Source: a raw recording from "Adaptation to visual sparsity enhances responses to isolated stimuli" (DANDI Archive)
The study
The authors image genetically targeted motion-vision neurons in the optic lobe of living, head-fixed flies viewing light and dark patterns, and ask how ON (brightening) and OFF (darkening) pathways adapt to stimulus sparsity, that is, whether contrast changes are rare and isolated or dense.

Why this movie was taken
It is one of many recordings across cell types (here L1; others include Mi1 and T4/T5), collected to compare their responses. It was not chosen for what it shows and may be uneventful. L1 lamina neurons, input to the ON pathway, express GCaMP6f (brighter = more calcium) in a 2-7-day-old female. One two-photon plane; top: fluorescence; bottom: change from each pixel's clip median (grey none, white brighter, black dimmer). First minute of 15 min: 195 frames, each averaging 4 raw frames, about 0.31 s apart, using the stated 13 frames/s (the file also carries a conflicting rate of 3). Smoothed; motion and bleaching not further corrected. Paired black and white edges may be tissue motion; faint stripes, stray light. Stimulus identity and times, and scale, are not recorded.

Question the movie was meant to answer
Does L1 calcium fluorescence change during this minute, where and when, and can any change be told apart from tissue motion or noise?

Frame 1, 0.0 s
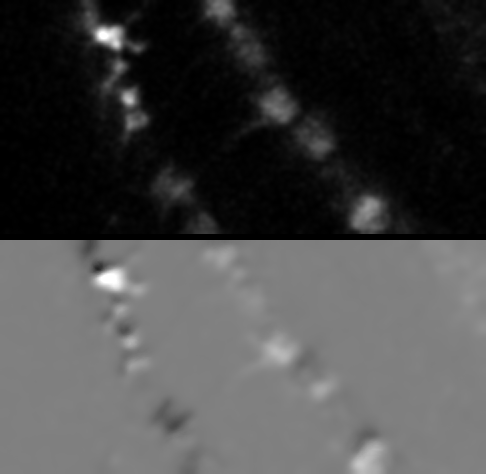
L1 neurons carry the photoreceptor signal from the lamina into the medulla, one per visual column. Known work shows that R1-6 photoreceptors release histamine, which opens chloride channels on L1, so L1 hyperpolarises and its calcium falls when light brightens, then rises when it darkens. L1 terminals release glutamate, which inhibits ON-pathway targets such as Mi1 and Tm3 through GluClα, so brightening relieves that inhibition. The experiment asks whether sparse or dense contrast changes alter these responses.

L1 normally arborises in medulla layers M1 and M5. The two roughly parallel rows of GCaMP6f-labelled swellings probably represent those layers, with repeated knobs belonging to neighbouring columns; a thin neurite leaving one rounded terminal toward the other row fits an axon linking them. The frame alone does not show which row is which.

The terminals already differ in brightness, but expression and focal depth contribute as well as calcium. Relative to the minute's median, several terminals in the rounder row and the brightest knob of the other are high, while the lowest terminals of that row are low. Adjacent dark and bright edges suggest that the tissue sits slightly displaced from its usual position, so one frame cannot establish calcium activity.

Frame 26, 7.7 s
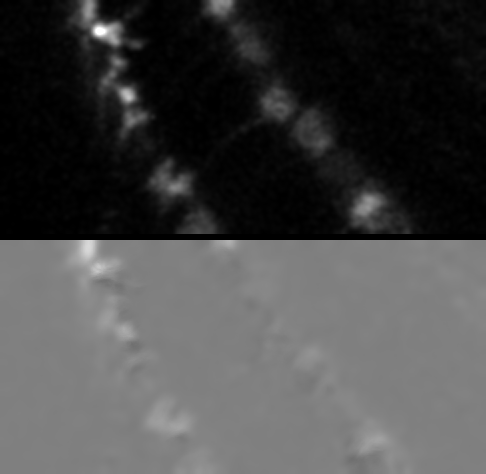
L1 calcium begins to fall and recover in both medulla layers, probably because the fly sees repeated light changes. Fluorescence climbs by 0.9 s, falls at 4.3-4.6 s, recovers at 5.5 s, falls to its lowest at 6.5 s and recovers by 7.7 s. The swings after 4 s reach about 20-30% in the knobby row and about half that in the rounder row, and whole terminals dim without the paired edges of sliding. Another L1 fly recorded in the same way dims and recovers at these moments and a third does so less clearly, which tissue movement would not explain. In other work, L1 calcium runs opposite to that of its ON targets during full-field flashes (PMC6845231), so the falls probably mark brightening and the recoveries darkening.

At 6.5 s the middle knobs, the neurite-bearing terminal and the lower branched knob of the knobby row all dim from their earlier levels. The branched knob stays near its median only because it started from a raised level, so both layers change in the same direction.

Slower changes are movement. During the first 3 s the medulla settles from an initial displacement, the neurite-bearing terminal loses its early excess, and the thin neurite comes into view farther toward the knobby row, so the plane now probably cuts a longer stretch of axon.

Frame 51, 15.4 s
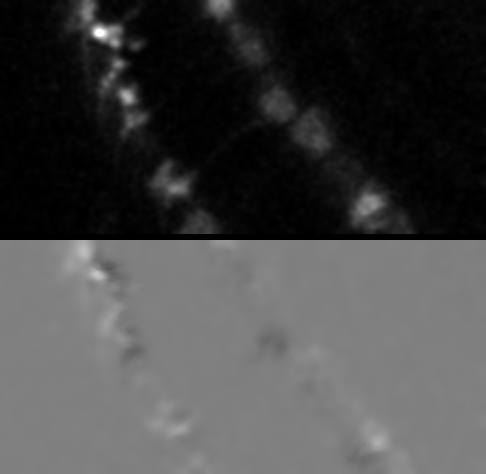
L1 calcium keeps rising and falling about every 2 s in both layers, while a separate movement shifts the medulla. The terminals dim near 8.6, 10.5, 12.6-12.9 and 14.8 s and brighten near 9.5, 11.7 and 13.8 s. The knobby row swings by about 20-25% and the rounder row by about 10%, and the rhythm remains when terminals are followed through the shift. Two other L1 flies keep the same rhythm, so a shared visual stimulus is its probable source. With L1's known polarity, each dimming probably follows brightening and should relieve the glutamate inhibition of ON cells.

The medulla slides abruptly at 10.2 s, is farthest out at 10.5 s, then relaxes over about 5 s. Knobs in both rows lose signal on one edge and gain it on the other, as a block of tissue would. Muscle or proboscis movement pulling on the brain is a likely cause. This single slide does not repeat at the calcium rhythm.

The neurite shows best at 11.7 s, reaching close to the branched arbor, which makes that arbor its probable partner in the same L1 cell. Both partners are brighter at 11.7 s and dimmer at 8.6 and 14.8 s, as a voltage change spreading through one cell would produce.

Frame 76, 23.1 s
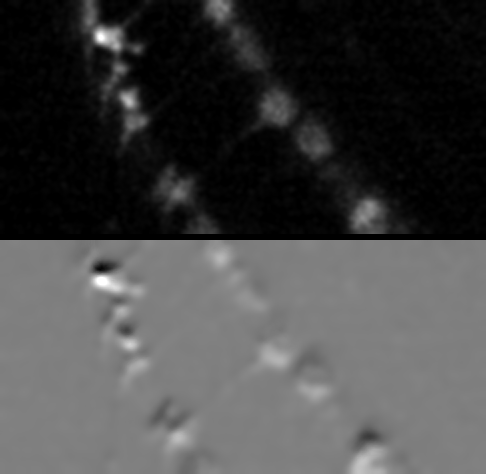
The 2 s calcium rhythm in L1 ends during this interval. Both layers peak at 15.7 s, dim at 16.6-16.9 s and brighten again by 17.5-18.2 s. The expected next fall does not come; instead the knobby row declines gradually from about 20% to 5% above its median by 21 s, while the rounder row changes little. Two other L1 flies stop cycling at the same time, so the stimulus probably changed then. The slow decline could be adaptation of L1 or its photoreceptors to a steadier scene.

The 16.6 s dimming includes the branched arbor, which stays above its median but falls from its own peaks. It therefore agrees with its probable partner, and the earlier 6.5 s dimming gains support as calcium. A sharper drop at 21.5 s lowers the knobby row by nearly another 10%, just before the tissue moves. The other flies drop at that moment too, so it is probably another stimulus response.

The medulla then slides from 21.8 s toward the branched arbor's end, with a pulse at 22.2 s and a larger shift at 23.1 s. Knobs show paired edges, the neurite-bearing terminal brightens and the branched arbor loses its upper part. These opposite signs fit a displaced and tilted plane rather than whole-cell depolarisation.

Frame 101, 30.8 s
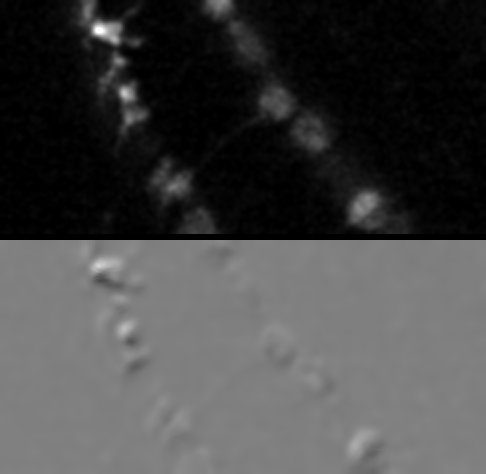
The medulla begins to jerk strongly, and its movement now outweighs any L1 calcium signal. The slide peaks at 23.4 s, relaxes, and a second one peaks at 25.8 s. At 28.6-29.2 s both rows jump farther still, hold for about 1 s, then return past their usual place by 29.5 s. Such abrupt, reversible motion probably comes from muscle or proboscis contractions rather than slow drift.

The large jerk also changes the depth of the cut. A second thin axon appears between the upper rounded terminals and the lower middle knob, and a third is faintly visible beside the next rounded terminal at 28.9 s. Both axons vanish with the recoil, as expected if each column contributes one L1 axon passing between two layers. During the jerk the neurite-bearing terminal brightens by roughly 75% while the branched arbor dims by about a quarter, even after allowing for the slide. Whole-cell depolarisation would not move probable partners in opposite directions.

No 2 s calcium rhythm is clear any more. Just before the jerk, at 27.7 s, the middle knobs and neurite-bearing terminal dim, with little change in the branched arbor. Another L1 fly also falls between 27.1 and 27.7 s, so a small response to the stimulus is possible, but the plane was still recovering from the 25.8 s slide.

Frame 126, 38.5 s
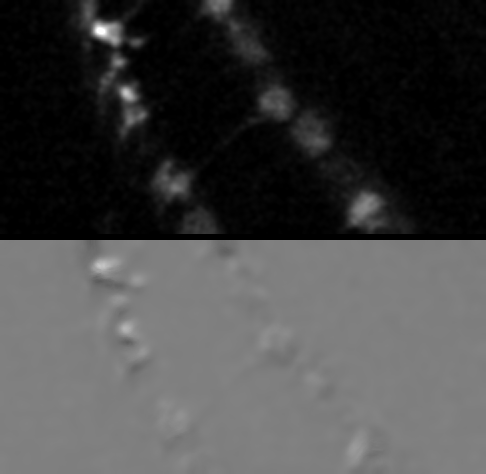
The medulla jerks twice and recovers, and this movement rather than L1 signalling causes the largest changes. After a small pulse at 31.7 s, knobs in both rows jump toward the branched arbor's end at 33.8-34.2 s and return by 34.5 s. They jump again at 35.4 s, partly relax at 35.7 s, move out once more at 36.0 s and are almost back by 36.3 s. Such quick, reversible, uneven motion fits brief muscle or proboscis contractions.

Each jerk also changes the plane's depth. The second axon returns between the upper rounded terminals and the lower middle knob, then is lost when the tissue returns, supporting the idea that the rows are two layers of the same cells. The neurite-bearing terminal brightens while its probable partner dims over most of its area, as in the 28.6-29.2 s jerk, again arguing against whole-cell depolarisation.

Between and after the jerks L1 fluorescence stays close to its median and no 2 s cycling is visible. The brightest and middle knobs sit slightly above median at 32.0 and 37.2 s with little paired darkening. Slightly raised calcium is possible, but a small focus difference could do the same.

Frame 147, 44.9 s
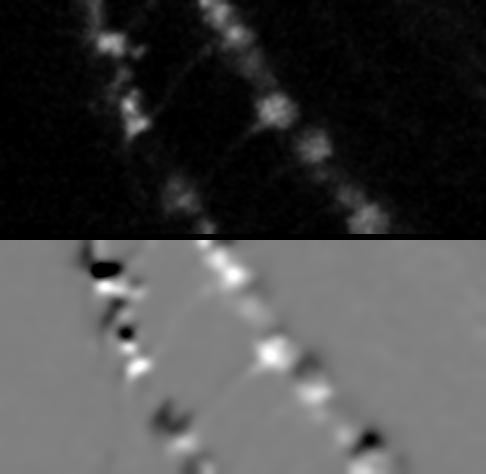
The medulla jerks twice more, and during each jerk L1 brightness follows its position. Both rows slide toward the branched arbor's end at 40.6 s, are farthest out at 40.9 s and stay displaced until 41.8 s. They rebound past their usual place by 42.8 s, then slide out again from 44.6 to 44.9 s. This fits repeated muscle or proboscis contractions pulling on the brain.

Each slide repeats the earlier pattern: the neurite-bearing terminal brightens while its probable partner loses signal over most of its upper part. The terminal has little matching dark edge, so sideways motion alone does not explain its gain; a deeper or shallower cut probably does. The second axon is already visible at 40.9 s and again at 44.6-44.9 s, linking the upper rounded terminals to the lower middle knob. Both its ends brighten, as whole-cell depolarisation would predict, but the axon's entry into the plane favours motion.

One small change comes while the tissue is still. At 40.0-40.3 s, just before the first slide, the knobby row brightens by nearly 10% with the rounder row unchanged. A second L1 fly brightens at the same time but a third does not, so this is a possible stimulus response at most.

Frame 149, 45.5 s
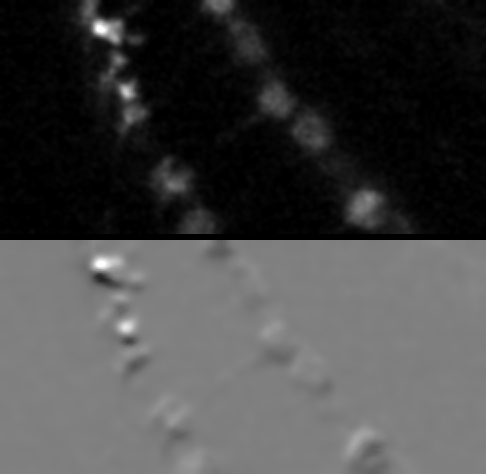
The medulla springs back from the 44.9 s slide within about 0.6 s, and the L1 brightness differences collapse with it. The return is about 40% complete by 45.2 s and carries the tissue slightly past its usual place by 45.5 s, where several knobs and terminals gain signal on the edges that had lost it. Relaxation of a muscle or the proboscis, with the soft brain rebounding as at 42.8 s, probably explains this.

The neurite-bearing terminal and upper rounded terminals fall from well above median to near it, the branched arbor regains its upper part, and the second axon disappears. GCaMP6f can decay this fast, so speed alone does not exclude falling calcium. However, the probable partners change in opposite directions while axons leave the plane, which favours a change of depth. The brightening at both ends of the second axon at 44.9 s therefore loses support as depolarisation.

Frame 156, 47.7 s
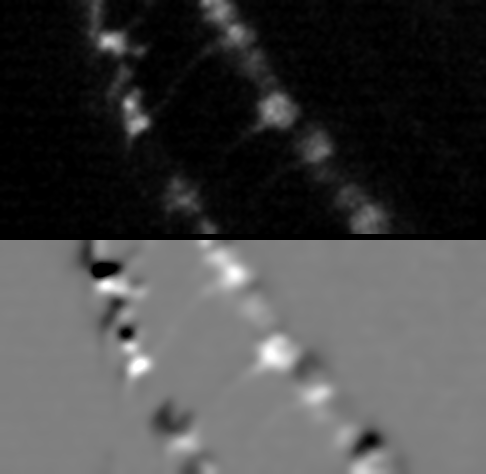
The medulla pauses, then jerks again, and L1 brightness follows tissue position as before. From 45.5 to 47.1 s the tissue sits slightly past its usual place, and terminal brightness changes little. During this pause the neurite-bearing terminal's axon comes into view almost to the branched arbor, strengthening the case that they belong to one L1 cell.

The slide starts by 47.4 s and is large by 47.7 s, probably another muscle or proboscis contraction. The neurite-bearing terminal brightens in step, almost without a dark edge, while its probable partner loses its upper part and the axon between them shortens again. Calcium in that terminal could be rising, but a changed depth explains all three.

The second axon returns, and the very faint third one shows again beside the next rounded terminal, as in the 28.9 s jerk and as expected if each column contributes one L1 axon. Because the same axon and brightness pattern returns with each slide, a stimulus-driven response would have to coincide with movement every time, which is less likely.

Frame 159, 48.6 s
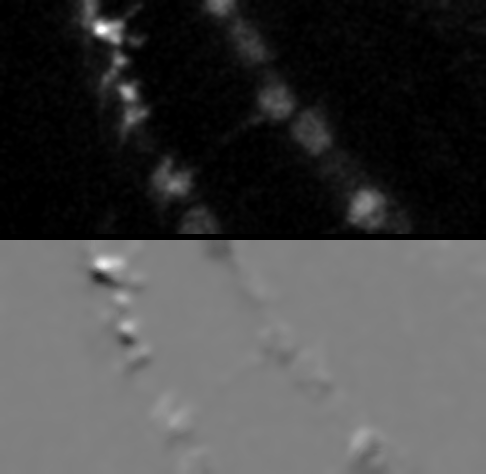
The medulla holds its displaced position until 48.0 s, then springs back by 48.6 s, and L1 brightness again follows. During the hold, the neurite-bearing terminal stays bright and its probable partner, the branched arbor, stays low. Both then return to near their medians together with the tissue, the arbor ending slightly above. The knobby row overshoots a little, gaining signal on the edges that had lost it, as in the 45.5 s recoil. Relaxation of a muscle or the proboscis probably released the soft brain again.

At 48.3 s the knobs look smeared and the differences are roughly halved. That frame probably averages displaced and returning tissue, so its intermediate brightness should not be read as GCaMP6f decay. The second and third axons leave the plane by 48.6 s, so depth changes too. Partners moving in opposite directions still argue against a whole-cell voltage change, though a small local calcium signal could be hidden.

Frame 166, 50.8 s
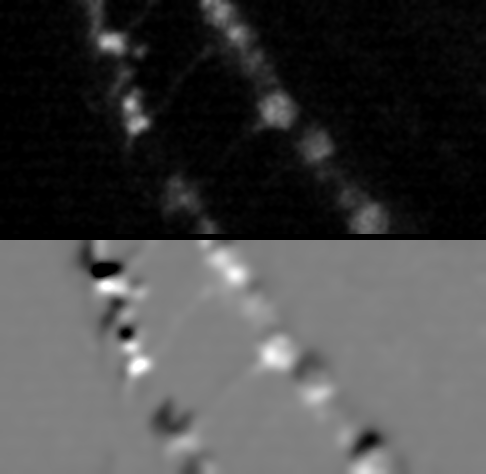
The medulla rests for about 1.5 s, then jerks again by 50.5 s and farther by 50.8 s, probably with another muscle or proboscis contraction. The pause is informative: at 49.8 s the tissue sits almost exactly at its usual place, and the terminals in both layers are almost at their medians. L1 calcium therefore shows no clear departure from its typical level once position is matched, although the median itself comes mostly from resting moments. At 50.2 s the tissue shifts slightly the opposite way before the slide.

The slide repeats the earlier pattern. The neurite-bearing terminal and upper rounded terminals brighten with little dark edge, while the branched arbor loses its upper part. The second axon returns, and the lower middle knob at its end brightens too, below a dark edge. Calcium could rise in that second cell, but opposite changes in the first probable pair and axons entering or fading favour a tilted or deeper cut.

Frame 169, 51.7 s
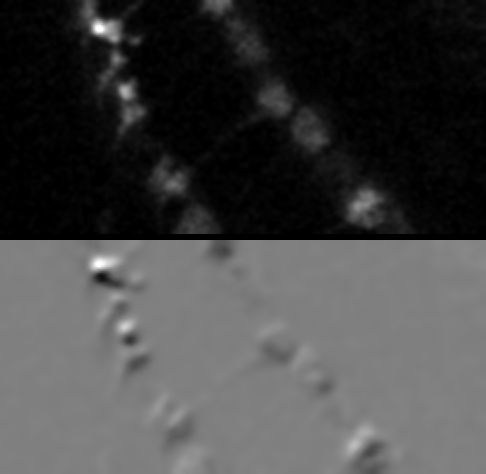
The medulla holds its displaced position until 51.1 s, then springs back, and L1 brightness again returns with it. By 51.4 s the tissue is almost at its usual place and both layers are close to their medians, much as at 49.8 s before the jerk. By 51.7 s it has overshot, leaving paired edges on the knobs, as expected if a muscle or the proboscis relaxed and released the soft brain.

A calcium rise during the jerk might have left a decaying GCaMP6f tail. Only a slight excess remains at 51.4 s, in the middle knobs and neurite-bearing terminal, while the second axon is still faintly visible, so incomplete return of the plane could explain it. Fast decay cannot be excluded. However, the branched arbor regains signal while its probable partner loses it, and the axon between them lengthens almost to the arbor by 51.7 s, which favours a changed depth over whole-cell repolarisation.

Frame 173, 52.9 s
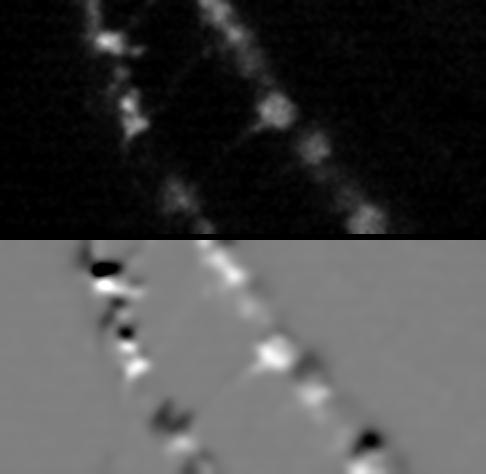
The medulla rests slightly past its usual place until 52.3 s, then jerks again, and L1 brightness changes only once the tissue moves. During the rest both layers hold nearly steady and the axon stays visible almost to the branched arbor, so no calcium change precedes the jerk. By 52.9 s both rows have slid toward the branched arbor's end of the row. This slide starts about 2 s after the previous one, against about 3 s between the two before it, so the muscle or proboscis contractions probably behind them are repeated but not strictly regular.

The neurite-bearing and upper rounded terminals brighten with little dark edge, while the branched arbor loses its upper part and the axon between the probable partners fades. The second axon returns only faintly. At 52.6 s the arbor has already dimmed, but the smeared terminals suggest averaging across movement rather than falling calcium. A changed depth still explains the opposite signs best, though local calcium changes could be hidden.

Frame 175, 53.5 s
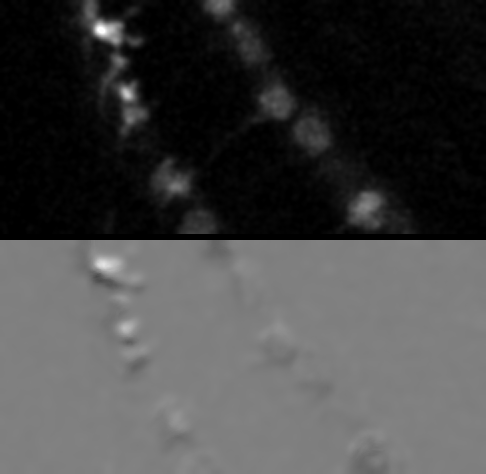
The medulla begins to relax by 53.2 s, then springs back by 53.5 s, again taking the L1 brightness pattern with it. The first step is small: knobs and terminals in both rows creep back slightly, and most of their differences shrink. The faster second step carries the knobby row just past its usual place, leaving the brightest and middle knobs with gains on the edges that had lost signal. As before, a muscle or the proboscis probably let go of the soft brain.

At 53.2 s, the neurite-bearing terminal has lost some of its excess, while the upper rounded terminals remain bright and the second axon is still faintly visible. Calcium could be falling in one column only, but uneven return of a tilted plane fits as well. By 53.5 s that axon is gone, the first reaches almost to the branched arbor, and the arbor has regained its upper part. Both probable partners end near median, with no clear calcium change left behind by the jerk.

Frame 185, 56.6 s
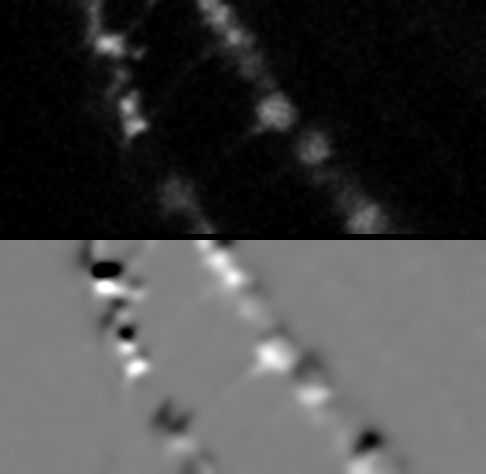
The medulla rests for about 2 s, then jerks again by 56.6 s, and L1 calcium still shows no clear change of its own. At 55.1 s the tissue is almost exactly at its usual place and both layers lie close to their medians, as at 49.8 s. The slight overshoot returns by 55.7 s with its paired edges, so even the small differences at rest follow position.

The start of this jerk is informative. At 56.0 s, before the large slide, the neurite-bearing terminal rises slightly, the branched arbor dims slightly and the axon between them shortens. A calcium change ahead of movement is possible, but the fading axon and opposite signs suggest that the plane's depth shifts first. By 56.6 s both rows have slid toward the branched arbor's end, these differences have grown, and the second axon is faintly visible. This jerk follows the last by nearly 4 s, again irregular, as muscle or proboscis contractions could be.

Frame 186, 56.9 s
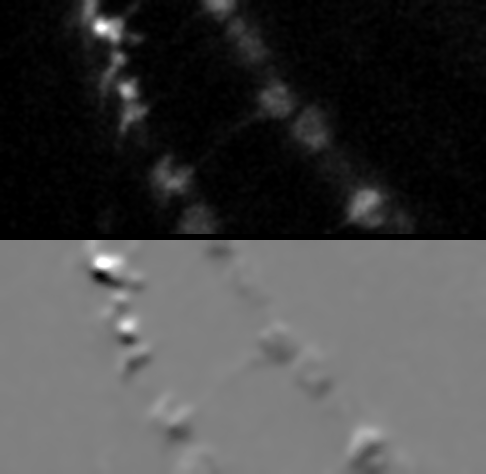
The medulla springs back within about 0.3 s and overshoots, and the L1 brightness pattern reverses with it. The brightest and middle knobs now gain signal on the edges that had lost it, as after earlier jerks, which fits a muscle or the proboscis releasing the soft brain. The tissue had already been well displaced at 56.3 s, so this jerk was about as brief as the one near 47.7 s.

The fall is a useful test of calcium. The neurite-bearing and upper rounded terminals drop in this one step from well above median to slightly below it. A large calcium rise would probably leave some GCaMP6f tail at this interval, and none is visible, though a small one could be hidden. Meanwhile the branched arbor regains its upper part, the axon again reaches almost to it, and the second axon disappears, so a changed depth again fits best. The slight dimming left in the rounded row could be lower calcium, but it comes with the overshoot.

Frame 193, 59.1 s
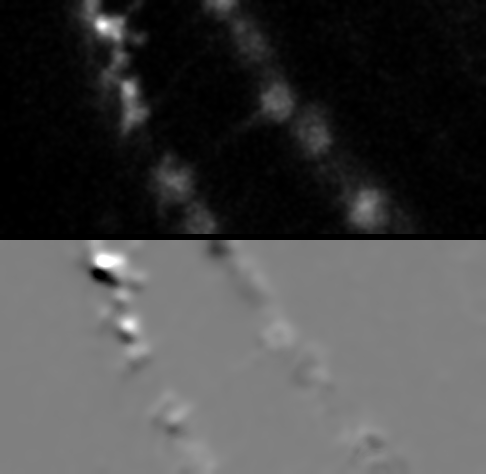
L1 calcium probably rises in both layers at 58.2 s, before the next movement begins. After a low level at 57.5-57.8 s, the knobby row brightens by nearly 20% and the rounder row by about 8% within one frame, and both stay up at 58.5 s. The branched arbor and the neurite-bearing terminal, probable partners, rise together, unlike their opposite changes during jerks. The tissue lies slightly past its usual place and moves little over this step. Two other L1 flies brighten at the same moment, so a shared visual stimulus is more likely than focus. By L1's known polarity the light probably dimmed, depolarising L1 and increasing its inhibitory glutamate release. Earlier, at 57.2 s, the neurite-bearing terminal alone dims across its width, which could be slow settling of the plane after the recoil.

The knobs fade again from 58.8 s, and by 59.1 s the plane's depth shifts. The axon between the partners, clearest at 58.8 s, shortens, the neurite-bearing terminal rises slightly above median and the branched arbor loses most of its excess. This resembles 56.0 s, so another jerk is probably starting, with the plane tilting before the large slide, though the softened outlines suggest averaging over movement.

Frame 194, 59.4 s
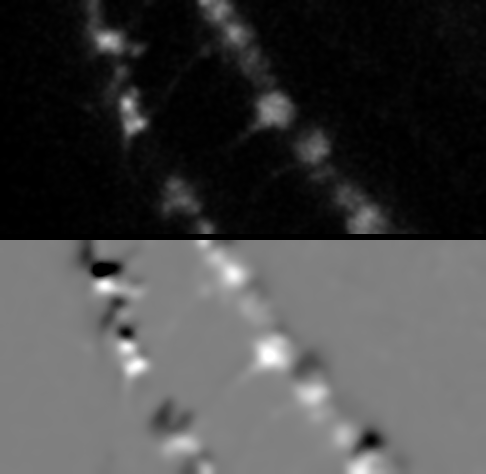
The medulla jerks again within about 0.3 s, as the small depth shift at 59.1 s suggested, and L1 brightness moves with it. Knobs in both rows slide toward the branched arbor's end, reversing the paired edges left by the overshoot. This jerk follows the last by nearly 3 s, within the irregular spacing seen before, and a muscle or proboscis contraction remains the probable cause.

The neurite-bearing and upper rounded terminals rise well above median with little dark edge, while the branched arbor loses its upper part. The brightest knob also becomes dimmer at its peak, so the two layers differ beyond simple sliding. Calcium could rise locally in the rounded layer, but the second axon and, faintly, the third return at the same moment, as at 47.7 s, so a tilted or deeper cut explains the combination better. Whole-cell depolarisation again fits poorly, because the probable partners change in opposite directions.

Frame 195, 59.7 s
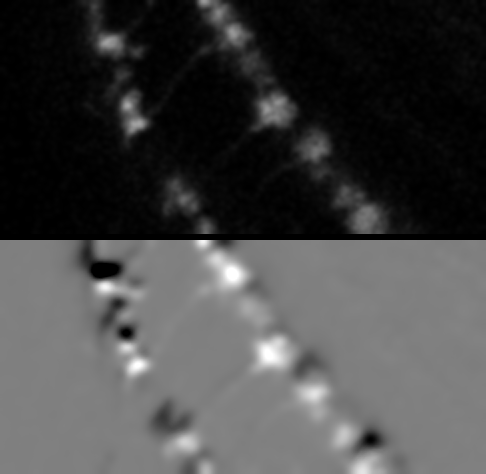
The medulla holds its displaced position after the jerk, and L1 brightness holds with it, as in the pauses at 48.0 and 51.1 s. The muscle or proboscis probably behind the jerk has not yet let go. The neurite-bearing and upper rounded terminals stay well above median, and the branched arbor stays low over its upper part, so no new calcium change stands out.

With the tissue steadier, several thin L1 axons become sharper. The second now runs almost continuously from the upper rounded terminals to the lower middle knob, and a faint neurite appears beside the brightest knob, supporting one axon per column. The first also lengthens toward the branched arbor, yet the arbor does not brighten. Axon length is therefore a looser guide to depth than earlier notes implied, and the 59.4 s frame probably blurred it. A tilted plane still fits the opposite signs, but a local calcium difference between the layers cannot be excluded.

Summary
L1 neurons carry photoreceptor signals into the medulla. In known work, brightening hyperpolarises L1, lowering its calcium and its glutamate release onto ON-pathway cells. The two rows of GCaMP6f-labelled swellings here are probably L1's arbors in M1 and M5, although which row is which remains unknown.

Two processes overlap. First, L1 calcium rises and falls about every 2 s from about 4 to 18 s, in both layers. It is lowest near 4.5, 6.5, 8.6, 10.5, 12.7, 14.8 and 16.8 s. Peak-to-trough swings are about 20-25% in the knobby row and 10% in the rounder row. The rhythm then stops, the knobby row declines slowly, and it drops again at 21.5 s. Both layers rise once more at 58.2 s.

Second, the living brain moves. It slides at 10.2, 22-23.4 and 25.8 s, then jerks near 28.9, 33.8, 35.4-36.0, 40.9, 44.9, 47.7, 50.8, 52.9, 56.6 and 59.4 s. The jerks from 44.9 s come about 2-4 s apart. Both rows slide together and spring back, later often overshooting; only the last jerk has not yet returned. Muscle or proboscis contractions are the probable cause.

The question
Yes, L1 fluorescence changes, and part of the change can be told apart from motion and noise. The 2 s rhythm persists when terminals are followed through the movement and does not track tissue position. It scales with each terminal's brightness, unlike an even glow of stray light. Two other L1 flies, which do not make these jerks, share the same rhythm, start and end. The 21.5 and 58.2 s steps are also shared. A common visual stimulus is therefore the probable driver, with falls probably marking brightening, but the stimulus times are not recorded. All times assume the stated 13 frames/s.

The largest changes, during jerks, are not good evidence of calcium. The rounded terminals brighten, parts of the knobby row dim and thin axons enter the plane, so depth changes as well as position. Small responses during jerks could be hidden. Small changes at 27.7 and 40.0 s remain ambiguous.

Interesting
1. The knobby row swings about twice as much as the rounder row in the 2 s rhythm. This could reflect different calcium entry or local inhibition in two layers of one cell, or more unresponsive background in the rounder row. I am confident of the rhythm and fairly confident of the difference, less so of its cause. Imaging both arbors of single labelled L1 cells during timed flashes would test it.

2. The brain jerks every 2-4 s late in the minute, often with holds and rebounds. This could reflect proboscis extension, gut or head-muscle contractions, or struggling. I am confident of the movement, but not its source. Filming the proboscis and legs, then restraining the proboscis or cutting candidate muscles, would test it.

3. Several thin axons cross between the rows, first during the 28.9 s jerk for the second and third, and clearest at 59.7 s. This is expected if each column's L1 links two medulla layers. I am fairly confident of the layout, less so of individual pairings, because no axon was followed through depth. A z-stack with sparse or multicolour labelling would settle them. Co-expressing calcium-insensitive tdTomato would also show whether the rounded terminals' brightening during jerks is only depth.

